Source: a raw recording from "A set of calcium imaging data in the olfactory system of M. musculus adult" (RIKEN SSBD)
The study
The collection holds in vivo two-photon recordings from sensory neurons, their axon terminals in glomeruli, and mitral/tufted cells. It was made to compare activity during nasal airflow and during odors at several dilutions.

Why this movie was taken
It is one trial of a concentration series that also includes acetophenone, other guaiacol dilutions and a blank. A living, tracheotomized mouse expresses GCaMP3 (brighter when calcium rises) in mitral/tufted cells; that these are dendrites in glomeruli is inferred. The odor, guaiacol 1:8100, is inferred from the file label. Artificial sniffing runs at about one cycle per 0.6 s (inferred). Stimulus times are not recorded; onset near 55 s is inferred from other trials, and the offset is unknown. Both panels show the same 497 x 24 µm strip, 0.66 µm per pixel, enlarged 3x. Top: fluorescence in gray, lightly smoothed. Bottom: dF/F against the mean of 48-53 s, with 4 µm blur: black no change, red +30%, yellow +80%, white +150% or more, blue -25%, cyan -50%. There are 208 frames, 0.106 s apart, each the mean of 3 scans, covering 48.0-69.8 s of a 73 s recording. Motion and bleaching are not corrected, and detector offset is not subtracted.

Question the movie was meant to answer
Does mitral/tufted fluorescence change during this trial at this guaiacol dilution, and if so where, when and in which direction?

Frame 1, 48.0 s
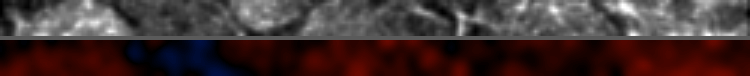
Mitral and tufted cells, the output neurons of the olfactory bulb, are being watched here, probably through the dendritic tufts they send into glomeruli. Each glomerulus collects axons from sensory neurons sharing one odorant receptor. Those axons release glutamate onto the tufts, while local interneurons inhibit both partners, so output-cell calcium can rise or fall. The GCaMP3 image fits this layout: rounded patches of labelled neuropil are separated by dark curved seams, probably unlabelled juxtaglomerular cell bodies or vessels, and thin bright processes probably belong to individual dendrites.

Because the mouse is tracheotomized, artificial sniffing rather than breathing moves air through the nose. In other work, airflow alone can drive sensory neurons and rhythmically modulate the bulb. The trial asks whether dilute guaiacol adds excitation or suppression beyond that rhythm, and in which glomeruli.

The tissue is now in its pre-odor state. Calcium signal is slightly above the baseline mean across most of the strip and slightly below it in the dim territory beside the bright glomerulus near one end. Such small, opposite deviations could reflect different sniff phases in neighbouring glomeruli, ongoing activity, or noise and slight motion. One frame cannot separate these, and this moment is itself part of the baseline.

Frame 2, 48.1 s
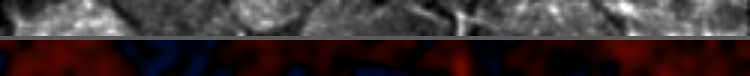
The output neurons remain in their pre-odor state, but a small fall in calcium is starting in part of the strip. The middle glomerular neuropil slips from about 7% above the baseline mean to about 2% above it. The bright glomerulus near one end stays about 8% above, and the dim territory beside it stays slightly below. A step of 5% across a whole glomerulus is larger than the roughly 1% that remains once the regular swing is removed, so it could be the waning part of a sniff-locked calcium rise, since one frame spans about a sixth of a cycle. GCaMP3 takes time to decay, so a single step still says little about firing.

The thin bright process, probably a dendrite, now stands out above baseline while tissue just beside it drops. The process brightens without moving sideways, so lateral tissue shift is a poor explanation; a brief dendritic calcium rise or a small change in focus would fit. Only recurrence at the sniff period would favour airflow-driven activity.

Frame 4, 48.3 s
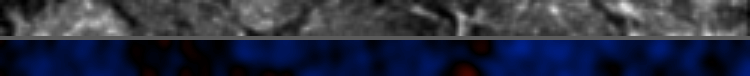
Output-neuron calcium signal falls together across most of the glomerular strip, going from slightly above the baseline mean to 5 to 9% below it in about 0.2 s. The side beyond the thin bright process drops first, and the bright glomerulus near the other end follows a frame later. The fall spans many glomeruli and continues over two steps, so it is a real shared event.

A common waning phase of airflow-driven input, with inhibition perhaps adding to it, would produce this, as GCaMP3 reports decaying dendritic calcium. The dim territory beside the bright glomerulus does not join in; it stays within about 2% of baseline. That argues against a uniform change in laser power and hints at weak or differently timed sniff coupling there. A small focus shift could still dim structures unequally, and the bright process still shows a small patch above baseline. A rebound within about 0.6 s would support a sniff rhythm, though motion locked to the sniff could look similar.

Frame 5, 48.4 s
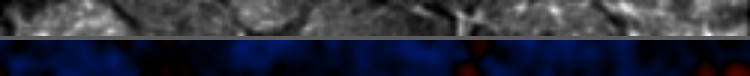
The output neurons are only starting to come out of the shared dip. Recovery is furthest along at the end of the strip beyond the thin bright process, where GCaMP3 signal returns from about 5% below baseline to near it. The glomerulus just beyond the process recovers about half of its 9% fall. The middle glomeruli and the bright glomerulus near the other end are still at their trough, about 4 to 7% below. The side that fell first is thus also the first to recover, which would fit glomeruli following one airflow rhythm at slightly different phases. A new round of sensory input, or release from local inhibition, could be raising dendritic calcium there.

This is still one partial swing, too short to establish a 0.6 s cycle. Small patches above baseline at the far end lie over bright structures at the strip's border, where slight tissue movement could create them. The dim territory stays near baseline, so it still shows little sign of joining the swing.

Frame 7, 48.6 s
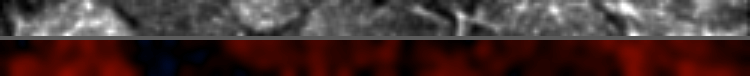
The output neurons complete one swing: GCaMP3 signal rebounds from 4 to 9% below baseline to 4 to 10% above it across most of the strip. The middle glomeruli and the end beyond the thin bright process cross baseline first, and the bright glomerulus near the other end catches up a frame later, repeating the order of the fall. High signal thus returns about 0.6 s after the first frame, as expected if each artificial sniff drives a fresh round of sensory input that lets calcium into the dendrites.

The dim territory beside the bright glomerulus changes by only 1 to 2% as its neighbours rise, within its own fluctuations, so this swing shows weak coupling and gives no evidence for an opposite response there. One cycle cannot exclude sniff-locked motion. Because this precedes the inferred odor onset, it gives the rhythm against which guaiacol must be judged.

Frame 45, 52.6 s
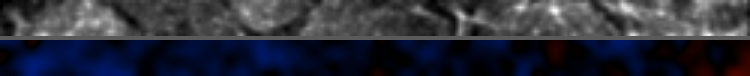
The output neurons remain in the same pre-odor state, still swinging with what is probably the artificial sniff. Several cycles later, GCaMP3 signal again runs from 5 to 9% below baseline to a similar amount above and back every 0.6 s, with no clear lasting gain or loss in any glomerulus. The low signal now is therefore a trough, not suppression.

The order also recurs: the end beyond the thin bright process rises and falls first and is already recovering, while the bright glomerulus near the other end lags and is still low. Over the pre-odor cycles the far end leads by roughly 50 to 80 ms, less than one frame. Such repeated lags favour glomeruli with different input timing or local inhibition over random noise. Sideways motion is too small to explain the swing, though sniff-locked depth motion or blood-flow changes remain possible.

The dim territory joins weakly and late: it rises with its neighbours, is still slightly above baseline as they start down, then falls below it too. Slower fluctuations, such as a rise near 51.7 s, are as large as its sniff swing. Guaiacol must now shift this rhythm's mean, size or timing.

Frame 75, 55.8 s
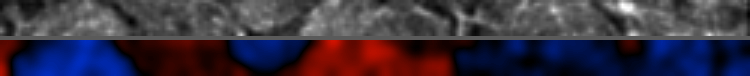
The output neurons keep the sniff rhythm but their mean levels now split by glomerulus, starting near 55 s, as expected if the stimulus has arrived. The broad glomerulus bordering the thin bright process is excited: GCaMP3 signal rises to about 9% above baseline, sinks to about baseline, then climbs to about 17% on the next cycle. That two-step build-up fits odor-driven sensory input renewed by each sniff. A sliver of neuropil at the strip's border, next to the bright glomerulus, also rises by about 12%.

The bright glomerulus near that end and the small round one beside the broad glomerulus sink over 0.3 to 0.4 s to nearly a fifth below baseline, then recover partly with the sniff. Tissue beyond the process falls too, by 12 to 15%, before its own partial recovery. The dim territory ends slightly above.

Opposite changes that follow glomerular borders argue against motion, bleaching or laser drift. They do not all report guaiacol, however. In the one blank trial checked, the bright and round glomeruli sink almost as far at the same time, without excitation of the broad glomerulus, while the far end rises. Their suppression therefore probably follows the switched airstream, through reduced sensory drive or inhibition from other glomeruli; the broad glomerulus's rise and the far end's fall are what odor adds. In other work, suppressed output-cell calcium nearly always came with reduced glutamate input [PMC8059884].

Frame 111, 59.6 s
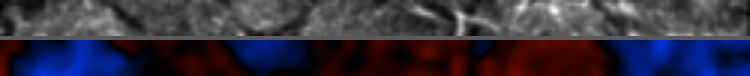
The output neurons keep a glomerulus-specific response over several more sniffs, but its balance has shifted. The broad glomerulus, which peaked at 15 to 18% above baseline in its first full cycles, now swings from just below baseline to about 14% above. Its early excitation has weakened modestly, perhaps through sensory adaptation or growing inhibition, while its side next to the thin bright process, and the process itself, have become more active.

The glomerulus just beyond the process was first suppressed, regained baseline near 57 s and is now strongly sniff-driven: GCaMP3 signal climbs from about 3% to 20% above baseline in about 0.2 s, then falls back. Both its mean and its swing exceed the pre-odor rhythm. The same rise is larger at guaiacol 1:2700 and begins with the first sniffs at 1:100, but is absent in the blank, so slow build-up of a weak odor input fits well. Past the dark seam the far end stays below baseline.

The bright and small round glomeruli also remain below baseline throughout the cycle, yet recover partly with each sniff. Suppression therefore lowers their mean calcium without abolishing rhythmic input, and its persistence supports sustained inhibition or reduced drive over a passing trough. The blank trial shows the same sustained lowering, so it need not involve guaiacol.

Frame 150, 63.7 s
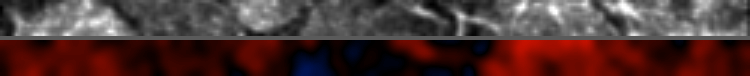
The output neurons have lost most of their split response and returned to a shared sniff rhythm. The bright glomerulus, the small round one and the far end leave suppression together between about 61.5 and 61.8 s, within one sniff. The blank trial's suppression ends within a few tenths of a second of this, so the stimulus has probably ended; inhibition fading during a continuing odor is unlikely. Each sniff now lets dendritic calcium rise as before, through renewed sensory drive or relaxed inhibition.

Recovery is not a simple return. The far end overshoots: its peaks reach 15 to 20% above baseline near 62.3 s before settling. This rebound is also seen at guaiacol 1:2700 but not in the blank. The broad glomerulus, excited first, now falls to about a tenth below baseline and rises only slightly above it at its peak, so an undershoot has replaced excitation; lingering inhibition or adapted sensory input could cause this. It too appears at 1:2700 and not in the blank, which argues against drift.

The glomerulus just beyond the thin bright process still swings from about 2% to nearly 20% above baseline, so its excitation outlasts its neighbours' suppression.

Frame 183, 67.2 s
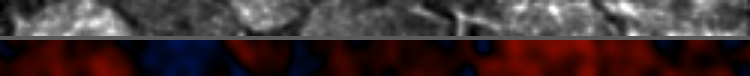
The output neurons have nearly returned to their pre-odor rhythm, so most of the glomerulus-specific response was reversible. The broad glomerulus keeps a fading undershoot: GCaMP3 signal swings from 6 to 10% below baseline to 1 to 5% above, with a mean about 3% low, as expected if lingering inhibition relaxes or sensory input recovers over seconds. The side by the seam stays lowest; tissue drift is too small to account readily for it. The bright and small round glomeruli swing about as they did before odor, the far end's rebound has gone, and it still leads the bright glomerulus.

The glomerulus just beyond the thin bright process keeps a residue, peaking 12 to 16% above baseline in the latest cycles and reaching about baseline at its trough, less than a few seconds earlier. Prolonged sensory drive, perhaps from slowly clearing odor, could sustain this.

The dim territory falls over about half a second from 7% above baseline to 4% below, partly out of step with its neighbours. Its slower fluctuations are as large as its weak, slightly late sniff swing, so this one fall does not establish a separate rhythm.

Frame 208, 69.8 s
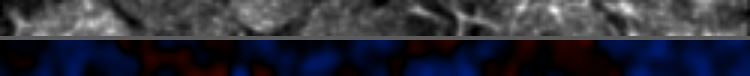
The output neurons end the trial in their sniff rhythm, with little further change in the odor response. Within one cycle, the bright and small round glomeruli fall 8 to 10% below baseline, rise above it together with the broad glomerulus, and sink again. The broad glomerulus's undershoot has almost gone. The far end again leads the bright glomerulus in falling and recovering, so airflow timing still differs between glomeruli.

The glomerulus just beyond the thin bright process keeps a reduced residue, swinging from about baseline to 15% above. Lingering odor drive could explain this, though a slow focus change remains possible. The dim territory shows a late rise of more than a tenth around 68.4 to 69.2 s and is back near baseline at the end. A single late event like this cannot be assigned to the odor.

In this trial, then, calcium changed in both directions after about 55 s: early excitation in the broad glomerulus, later excitation beyond the process, and reversible suppression elsewhere. The blank trial reproduces the suppression of the bright and round glomeruli, so that part is not evidence for guaiacol. It lacks the two excitations and shows the far end rising instead of falling, so those differences are the candidate odor response. Repeats at this dilution are still needed, and inhibition is inferred.

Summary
Mitral and tufted cells collect sensory input in glomeruli, where local interneurons can oppose it; GCaMP3 reports the resulting calcium, probably in their dendritic tufts. From 48.0 to about 55 s the output neurons swung 5 to 10% above and below baseline every 0.6 s, probably with each artificial sniff, with lags of up to about 80 ms between glomeruli. From about 55 s their mean levels split while the rhythm continued. By 55.8 s the broad glomerulus beside the thin process peaked about 17% above baseline, and a sliver at the strip's border also rose, while the bright and small round glomeruli had fallen nearly a fifth below. The glomerulus beyond the process was first suppressed, regained baseline near 57 s and peaked about 20% above by 59.6 s, as the broad one weakened. Suppression lasted from about 55.3 to 61.7 s, still rippling with the sniff. Then the shared rhythm returned, with a brief rebound at the far end and a fading undershoot in the broad glomerulus; the glomerulus beyond the process stayed raised, less and less.

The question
Yes, fluorescence changes, in both directions, and its timing fits the inferred onset. The broad glomerulus rises first (from 55.2 s), and the one just beyond the process later (above baseline from about 57 s, still raised at 63.7 s). The bright and small round glomeruli and the far end are suppressed until about 61.7 s.

Only part of this can be credited to guaiacol. In the one blank trial checked, the bright and round glomeruli fall by a similar amount (mean 12 to 13%, against 9 to 16% here) over the same period. The blank lacks the two excitations and the rise at the border, and its far end rises early instead of falling. The same excitations and far-end suppression appear at 1:2700, where the glomerulus beyond the process responds more strongly. Those are the likely odor effects. Stimulus times are unrecorded, and repeats at this dilution were not checked.

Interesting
1. Suppression in the bright glomerulus ends abruptly, within about one sniff near 61.7 s, and also occurs in the blank. A switched airstream may lower sensory drive, or recruit inhibition through other glomeruli. The timing is sure, the cause is not. Recorded valve times, imaging of sensory axons and blocking GABA receptors would separate these.

2. Sniff ripples persist during that suppression at about two-thirds of their earlier size. Mean calcium can thus fall while airflow timing still gets through. I am confident of the ripples; sideways motion is too small to make them, but depth motion could contribute. Imaging a calcium-insensitive marker, and changing sniff rate, would test this.

3. Neighbouring glomeruli differ in time: the far end repeatedly leads the bright glomerulus, and the glomerulus beyond the process responds late and stays raised. At 1:100 it responds from the first sniffs, so weak odor input probably builds up slowly there; receptor sensitivity, airflow arrival or local inhibition could set the rest. The lead is sure; the lasting rise is moderately so, because slow focus change is not excluded. Imaging sensory axons and output dendrites together, across repeats and dilutions, would show whether timing is inherited or made in the bulb.

